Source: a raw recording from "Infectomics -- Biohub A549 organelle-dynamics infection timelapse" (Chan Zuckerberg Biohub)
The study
The archive collects 3D timelapses of live A549 human lung adenocarcinoma cells carrying fluorescent reporters, imaged by label-free and light-sheet microscopy on the Mantis microscope, with or without flavivirus. With this marker, 45 fields in five wells received dengue virus (MOI 5) and 9 fields in one well were uninfected controls.

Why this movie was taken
It is one dengue field, from well B4, not chosen for what it shows. Left panel: fluorescence, green = SEC61B (endoplasmic reticulum), magenta = pAL40 (viral infection reporter). From general knowledge, not the record, such sensors are anchored in the endoplasmic reticulum and move into the nucleus once the viral protease cuts them. Right panel: label-free phase of the same field, one plane. There are 67 frames, 30 min apart, from 3 to 36 h after infection (taking the archive's 'hours post perturbation' as the first frame); 0.227 µm per pixel. Fluorescence is a projection that may not span the cells' whole depth, shown with gamma 0.7 and fixed contrast; the brightest parts can saturate. Bleaching, drift and focus are not corrected. Fields of one well can overlap.

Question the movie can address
Do reporter distribution, the endoplasmic reticulum and cell shape change during dengue exposure, and if so when and in which cells?

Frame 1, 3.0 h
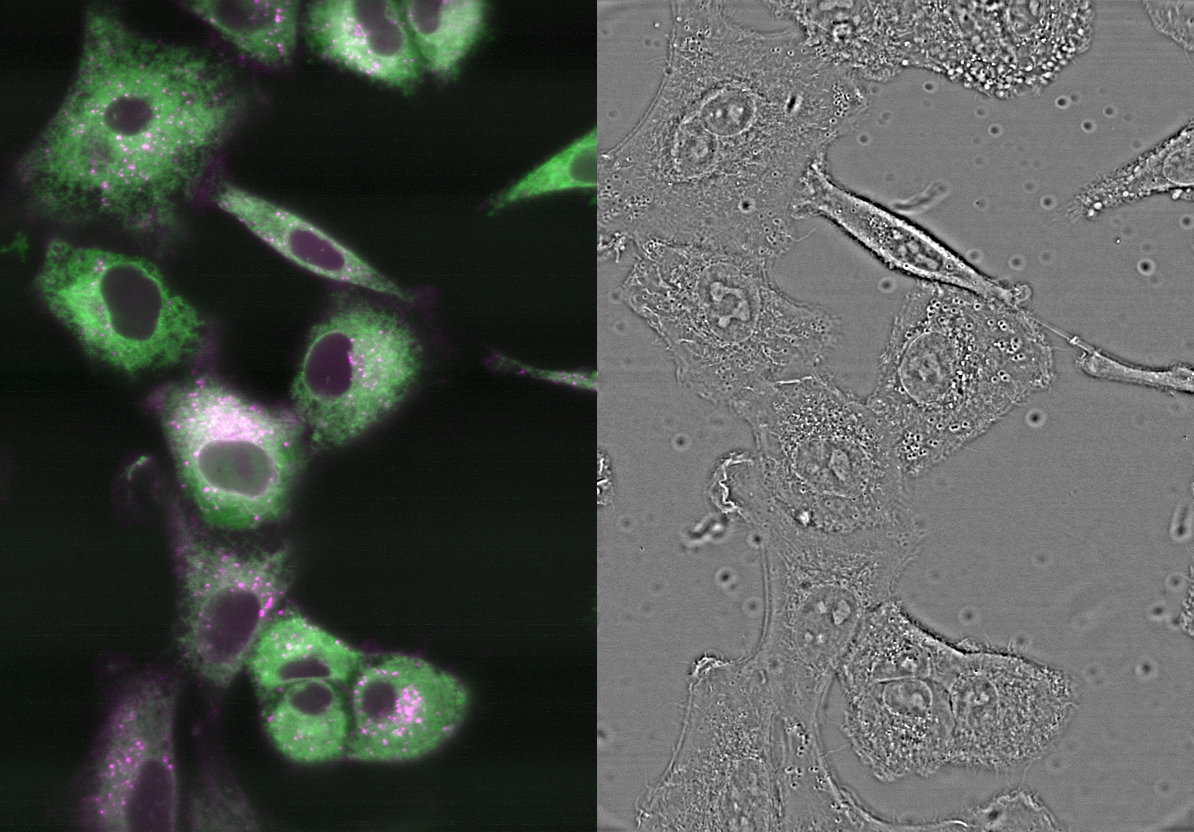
These A549 lung carcinoma cells carry two reporters: SEC61B, a subunit of the translocon through which new proteins enter the endoplasmic reticulum, marks that membrane network, and pAL40 reports infection. Dengue depends on this organelle. In other work, its RNA is translated there into one polyprotein, which the viral NS2B-NS3 protease helps cut, and the membranes are then remodelled into replication compartments. If pAL40 works as such sensors generally do, protease activity should free it from the membrane and let it gather in the nucleus, so each cell reports its own infection.

At 3 h no cell clearly shows that switch. SEC61B outlines nuclear envelopes and fills the cytoplasm, dense near the nucleus and resolving into a lacy network at thin margins. The pAL40 signal lies mostly in the cytoplasm, partly as puncta that are probably lysosomes or reporter aggregates, while nuclei stay dim. One central cell is bright around its nucleus and has a paler nucleoplasm, but SEC61B is raised there too, so out-of-focus membrane light or high expression is likelier than cleavage. Cells are attached, either flat or spindle-shaped, with intact nuclei and nucleoli. Reporter levels already differ between cells, so each is best compared with its own start.

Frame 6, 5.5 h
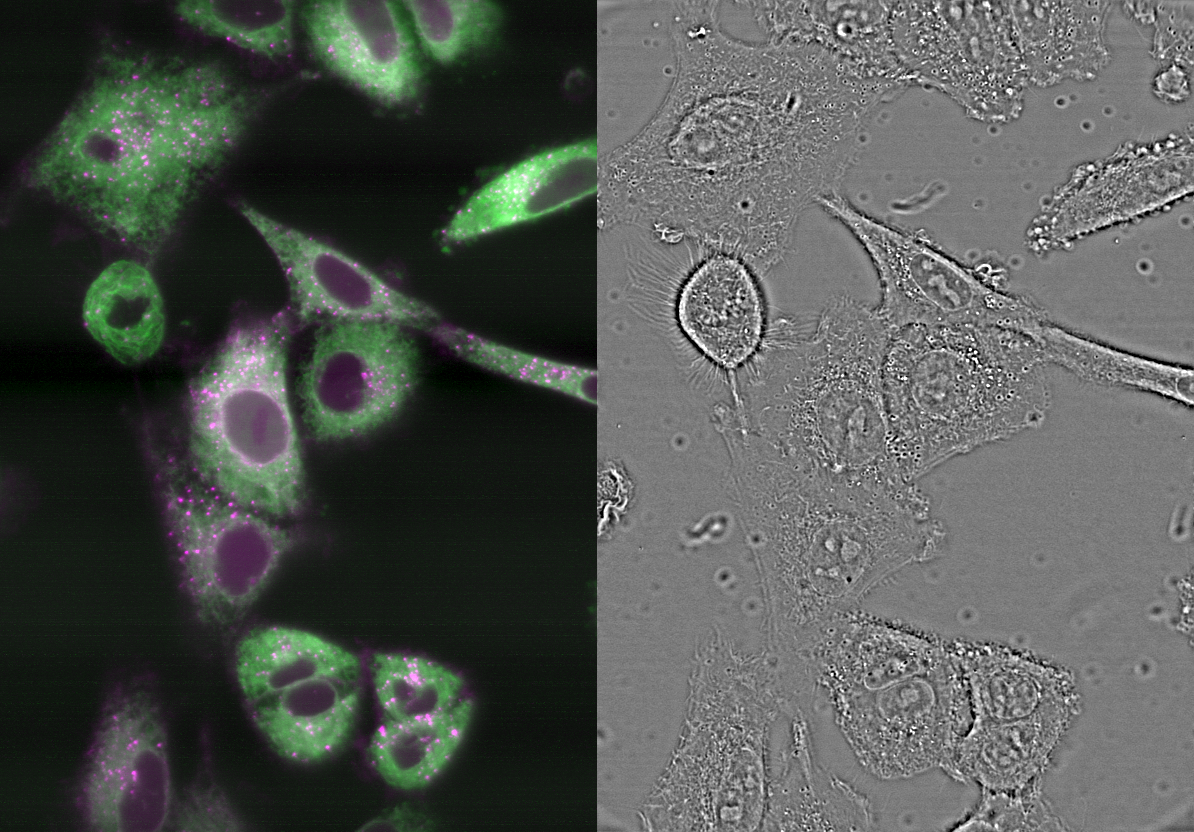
The cells are still running their division cycle, and at most one shows a first hint of viral protease activity. In the lower cluster, the cell rich in pAL40 puncta rounded up by 4.5 h, had become two daughters by 5.0 h, and by 5.5 h these are flattening again, each with its own nucleus. Both inherited puncta, as expected if these bodies persist through mitosis and are shared out with the cytoplasm.

The SEC61B-rich cell on the left was still spread at 5.0 h but is now round, held by retraction fibres. Its endoplasmic reticulum has changed from a lacy network to curved layers around an irregular clear centre. In other cells, mitotic membranes are pushed outward from the spindle and chromosomes like this, so mitosis is likelier than viral remodelling; its division has yet to be seen.

In the cell just below the central one, nuclear pAL40 has climbed at every frame and is about half as bright again as at 3.0 h, while SEC61B over that nucleus stays flat. It has not yet passed the cytoplasm, so this is a hint of early cleavage, not a switch. The central cell's perinuclear pAL40 has dispersed and its nucleus looks slightly richer in reporter, which is too small to interpret. Elsewhere, nuclei stay dimmer than cytoplasm.

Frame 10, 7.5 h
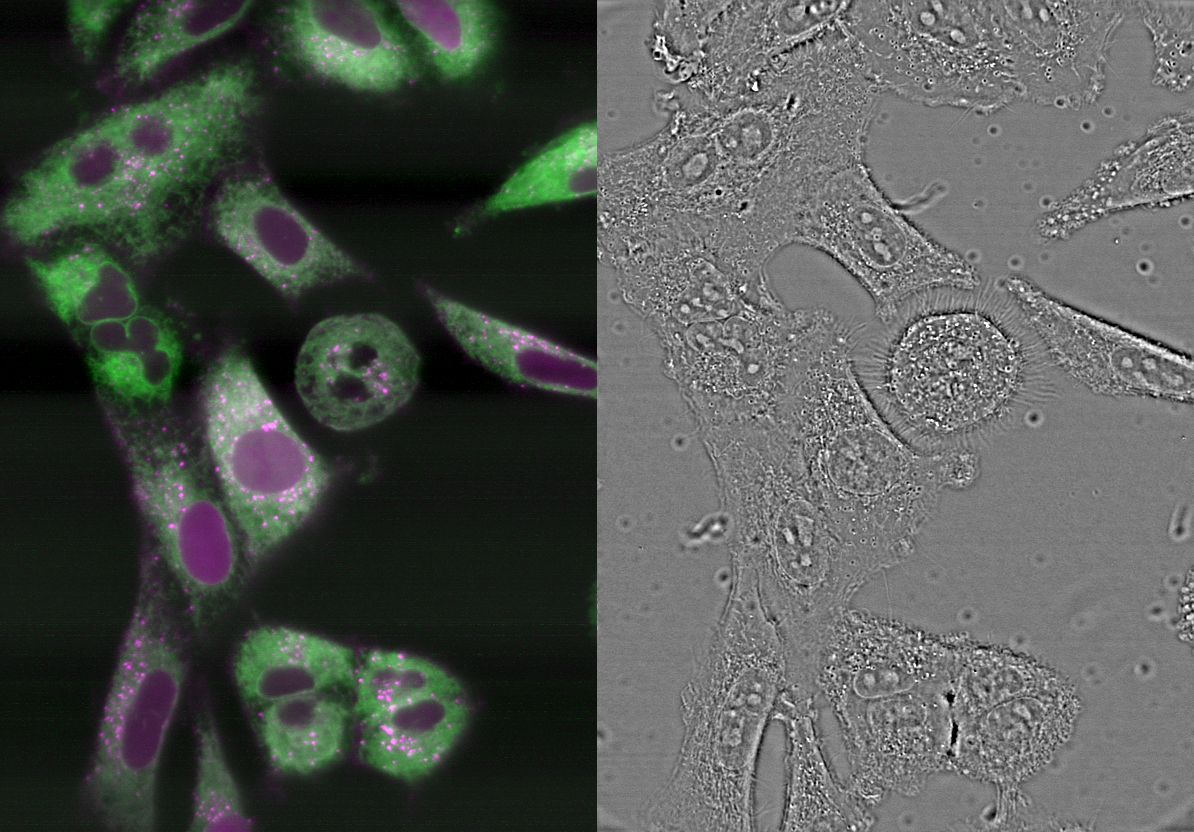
The first cells may now be releasing pAL40 into their nuclei, while division continues around them. In the cell just below the central one, diffuse nuclear signal has more than doubled since 3.0 h, passed that of the nearby cytoplasm around 6.0 to 6.5 h and is still climbing; the central cell and one at the top edge show smaller rises. SEC61B over that nucleus stays flat, as early protease cleavage would predict. But the cell has also narrowed, and a thicker nucleus would look brighter, so this stays provisional until it persists.

The rounded cell did divide: it was two daughters by 6.0 h, and by 6.5 h SEC61B-rich envelopes enclosed their nuclei, which remain lobed as the cells flatten. The central cell's neighbour developed SEC61B-lined folds across its nucleus from 6.0 h and is now round on retraction fibres, probably in mitosis; in other cells microtubules indent the envelope before breakdown.

The large upper-left cell clearly shows two nuclei in one cytoplasm, and both could already be made out by 4.5 h without any rounding, so it is probably binucleate. From 5.5 to 6.5 h one or both were hidden, probably because endoplasmic reticulum lay over them in this very flat cell.

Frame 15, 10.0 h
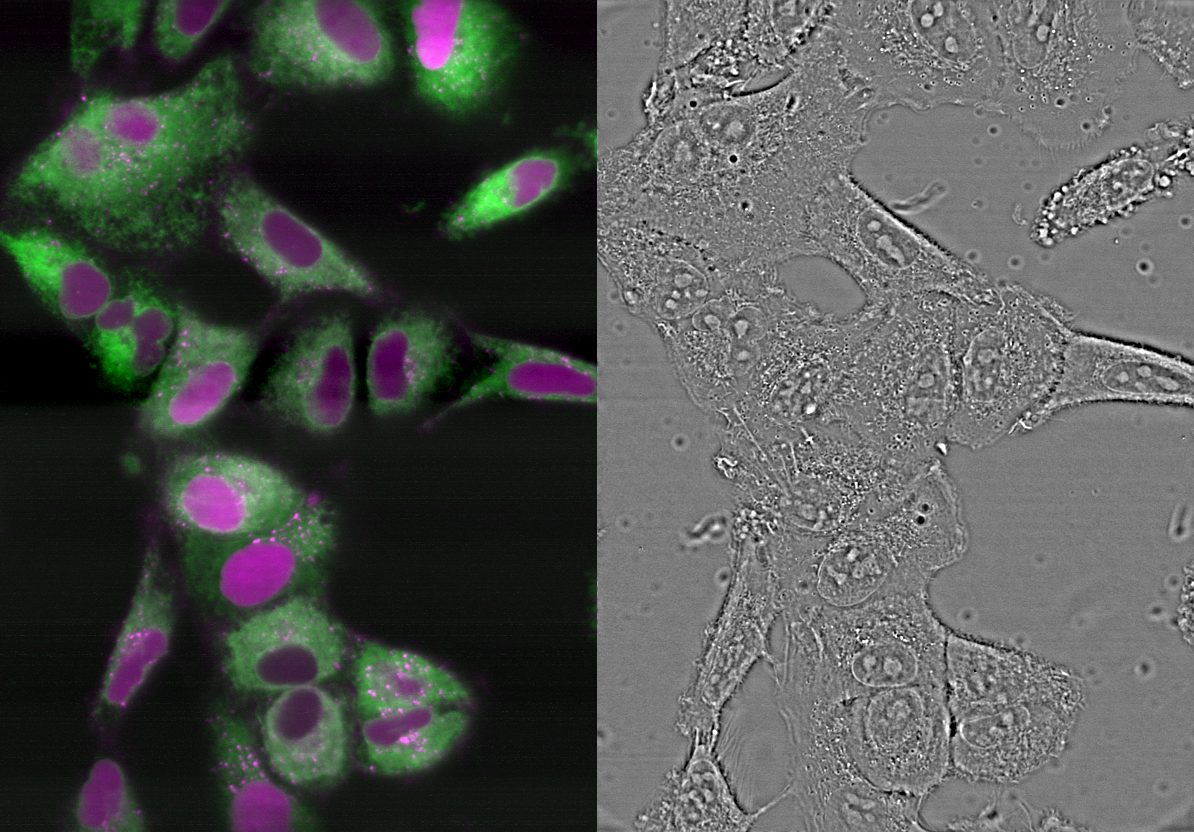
The nuclear shift of pAL40 is now stronger and looks real in several cells, consistent with early viral protease activity. In the cell just below the central one it has persisted and risen to about four times its 3.0 h level although the cell spread and its nucleus rounded, which weakens the thickness explanation. The top-edge cell's nucleus has brightened so far that it is nearly saturated.

The central cell indented its nucleus by 8.0 h, rounded by 8.5 h and was two daughters by 9.0 h; both now have nuclei richer in pAL40 than their mother's. Probably reporter already freed from membrane was imported as envelopes re-formed. Mitosis alone does not explain this: its rounded neighbour divided by 8.0 h, yet those daughters' nuclei remain much dimmer. The lower-left spindle cell also split, by 9.5 h. So these cells still divide while the reporter moves, and SEC61B returns to a perinuclear network without obvious remodelling. Basal release is a poor explanation, because nuclei in uninfected fields of this dataset generally stay darker than their cytoplasm at this age. With a similar dengue sensor in other cells, nuclear signal also began to rise at about 8 h (PMC9640912).

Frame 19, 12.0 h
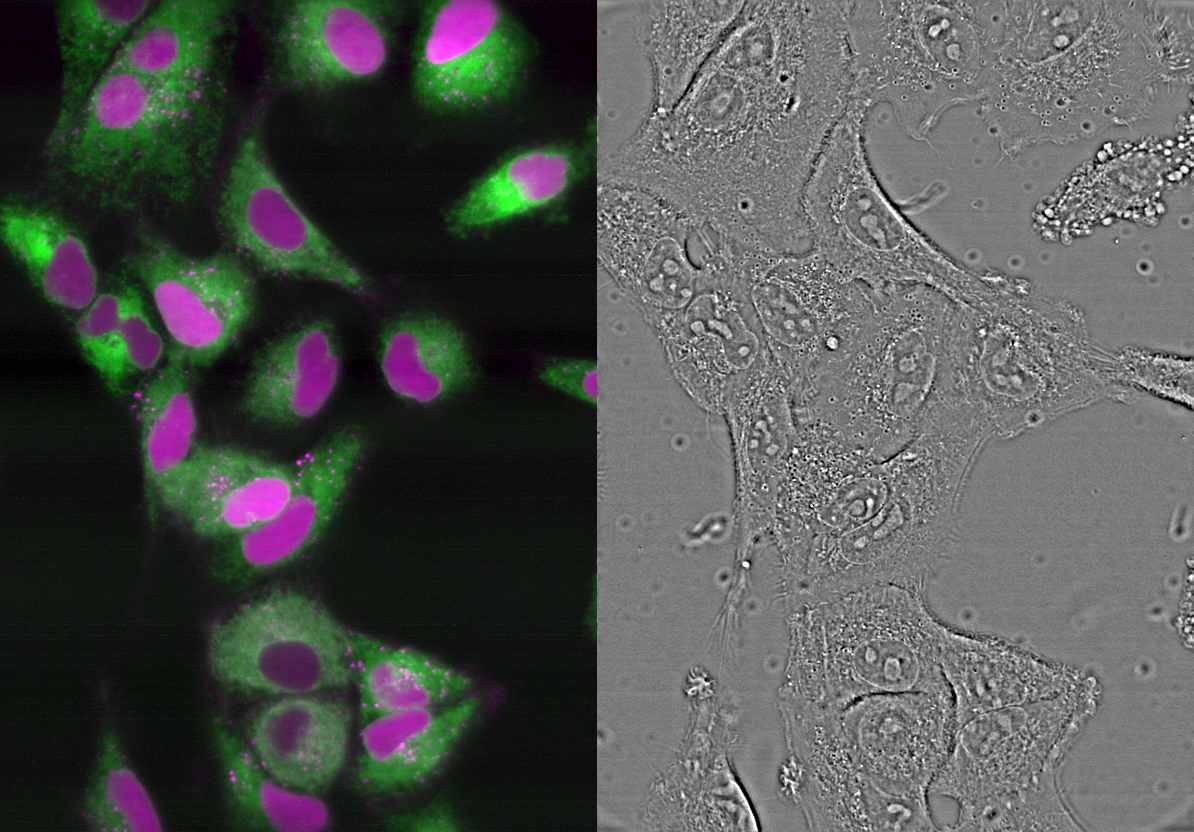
The shift of pAL40 into nuclei has become widespread but uneven, fitting an infection that most cells entered but that advances at different rates. Both central daughters brightened further, the upper one mostly after 11.0 h. The neighbour's two daughters, dim at 10.0 h, now clearly hold reporter in their nuclei; they lagged rather than stayed out. The rise also appears in the lower-right sisters and the upper-left cell. Two adjoining lower cells remain darker in the nucleus than in parts of the cytoplasm, so brighter illumination alone cannot explain the pattern; nor can simple basal release, since uninfected fields show no such shift at 12.0 h.

Most cells stay spread and motile without obvious SEC61B remodelling. One lower-left daughter migrated several nuclear lengths into the central group, drawing out a trailing tail, while the upper central daughter moved up as the intercellular gap largely closed. The isolated right-hand cell carries more surface blebs, possibly stress. In the upper-left cell, both nuclei moved within one shared cytoplasm, which supports true binucleation.

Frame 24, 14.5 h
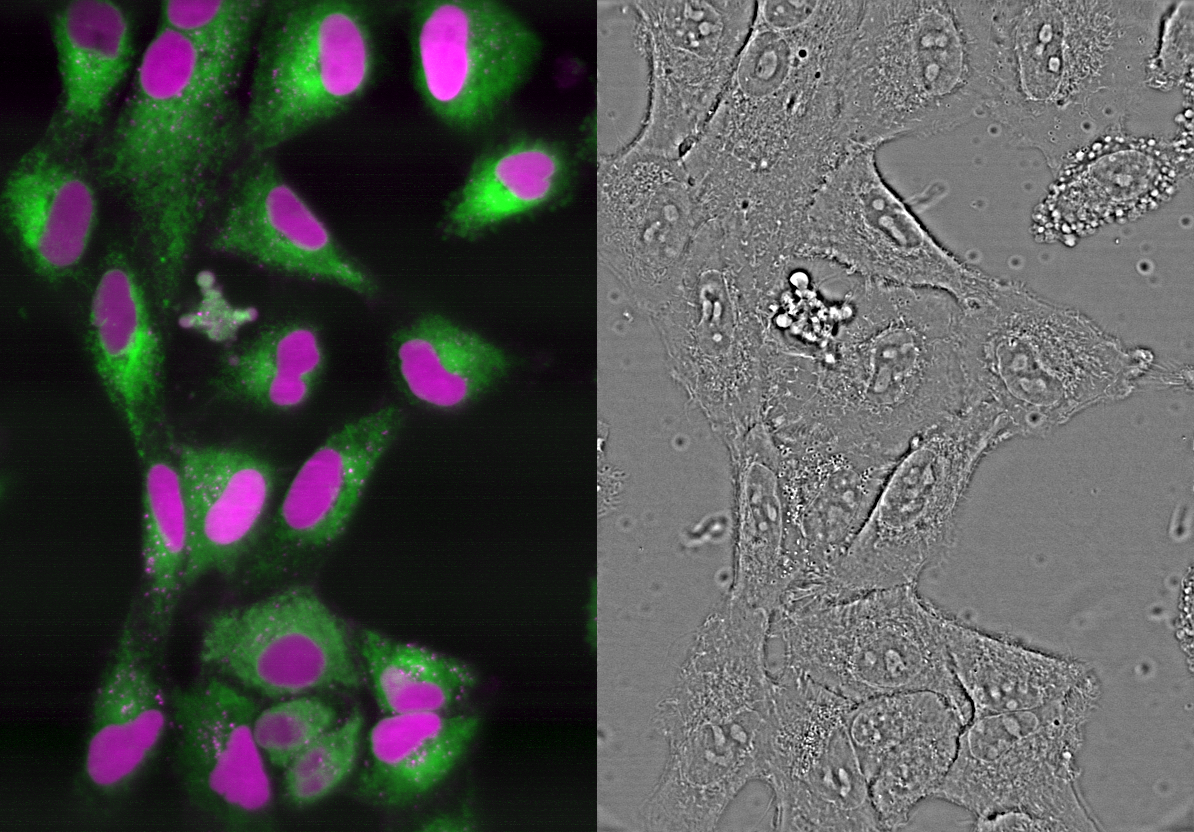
The upper central daughter, born at 9.0 h from the cell that was richest in pAL40, has died in a way that looks apoptotic, while its neighbours stay attached. After moving up against the left sisters it still had an intact, pAL40-rich nucleus at 12.5 h, although its body had narrowed. By 13.0 h it had collapsed into blebs and fragments, and its nuclear outline was lost. Compact reporter-rich bodies, perhaps condensed nuclear remnants, showed at 13.5 to 14.0 h and were gone by 14.5 h. Infection may have triggered this, but its own sister and other cells with equally bright nuclei survive, and one death could be background loss. The blebbed right-hand cell keeps its nucleus, so its blebs do not mean imminent death.

The two lower holdouts diverged. In the upper one, nuclear pAL40 rose clearly above the cytoplasm, as expected of delayed cleavage. The other rounded at 13.0 h and was two daughters by 13.5 h, whose nuclei remain comparatively dim, so mitosis again does not itself load the nucleus. SEC61B still shows no consistent remodelling in surviving cells.

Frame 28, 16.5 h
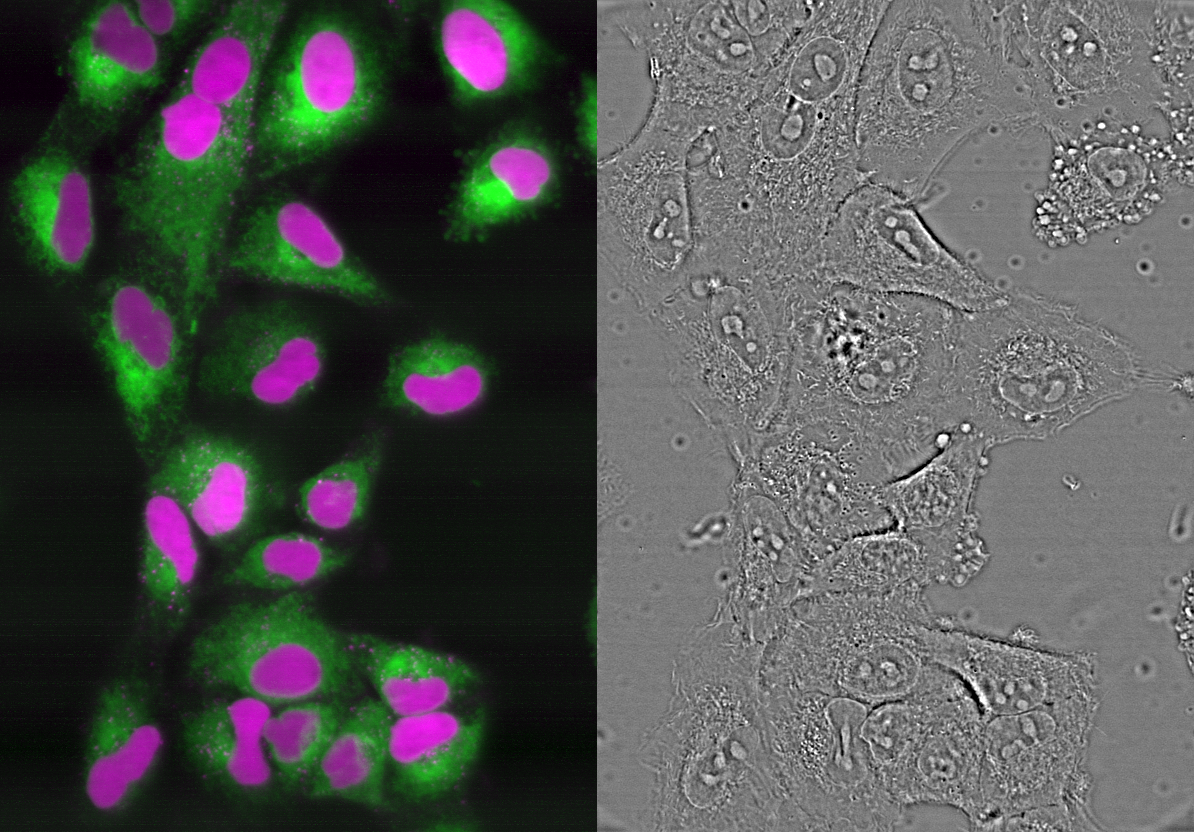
The nuclear pAL40 pool behaves as a soluble protein that nuclei actively reload, as expected of reporter cut free from membrane. The rightmost of the three cells above the lower cluster, the same cell whose nucleus began to fill first, still had a reporter-rich nucleus at 15.5 h. By 16.0 h it had rounded on retraction fibres and pAL40 was diluted through the whole cell, probably because envelope breakdown let it out. By 16.5 h two daughters had formed, and both nuclei were already rich in reporter again. A cell can therefore still divide some ten hours after its nuclear reporter passed its cytoplasm.

The last holdout's two daughters now also hold more pAL40 in their nuclei than in their cytoplasm, so nearly every cell has shifted.

The dead cell's blebs swelled into pale spheres by 15.0 h and lost their reporter by 16.0 h, suggesting secondary membrane rupture. Granular debris lies against the neighbour's nucleus, perhaps engulfed. The cell to its right bends its nucleus around a SEC61B-dense zone, possibly early remodelling or ordinary centrosomal organisation.

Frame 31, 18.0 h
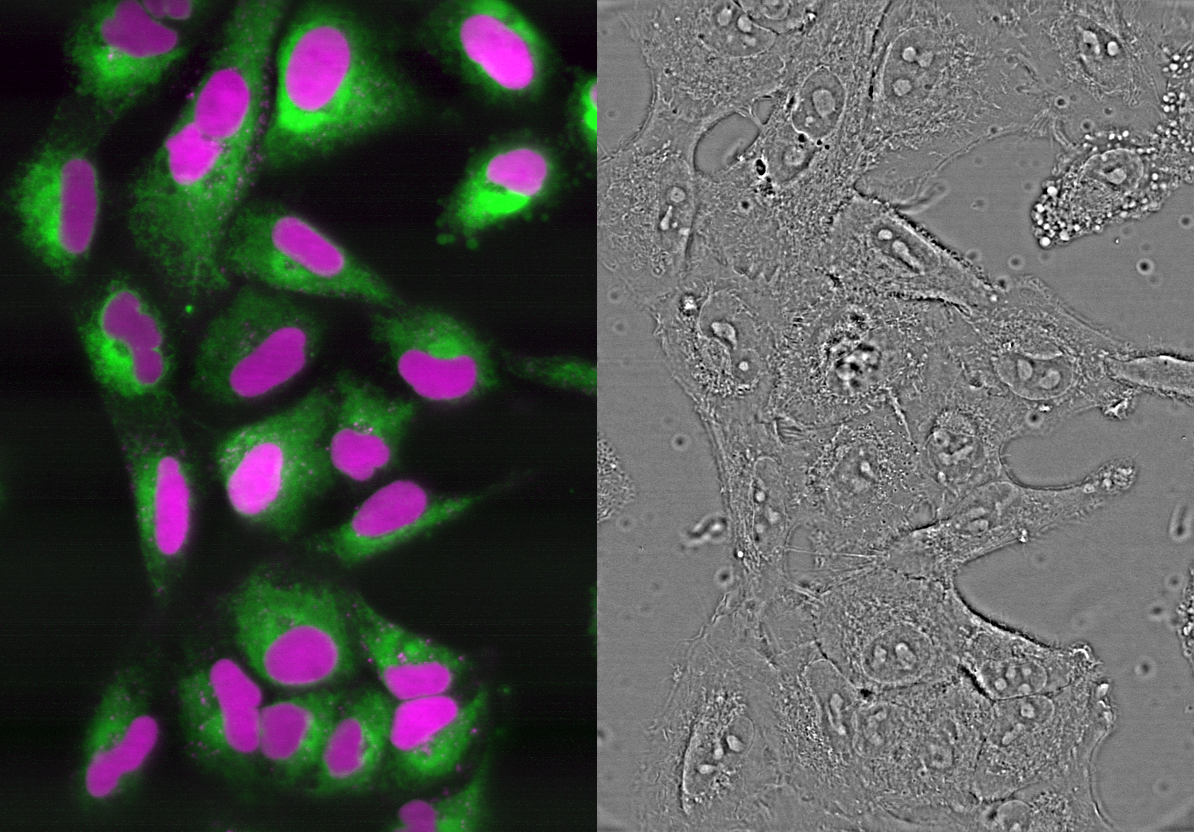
The infected-looking cells have settled into a state in which reporter stays nuclear and the endoplasmic reticulum starts to look more polarised in some of them. The newest daughters re-spread quickly: their nuclei enlarged and stayed rich in pAL40, and the lower one elongated and sent out a process by 18.0 h, so division did not reset the shift. The last holdout's daughters now hold nuclear reporter more evenly.

SEC61B has become denser beside the nucleus in the blebbed right-hand cell and the top-centre cell. In the left-middle cell, a SEC61B-dense zone lies against a nucleus that became constricted from 17.0 h. This could be early replication-membrane build-up, but cell narrowing, ordinary centrosomal organisation or, in the constricted nucleus, approaching mitosis would look similar.

No cell died or rounded. The granular debris has stayed with the neighbour's nucleus as that cell shifted, which favours engulfment or firm attachment.

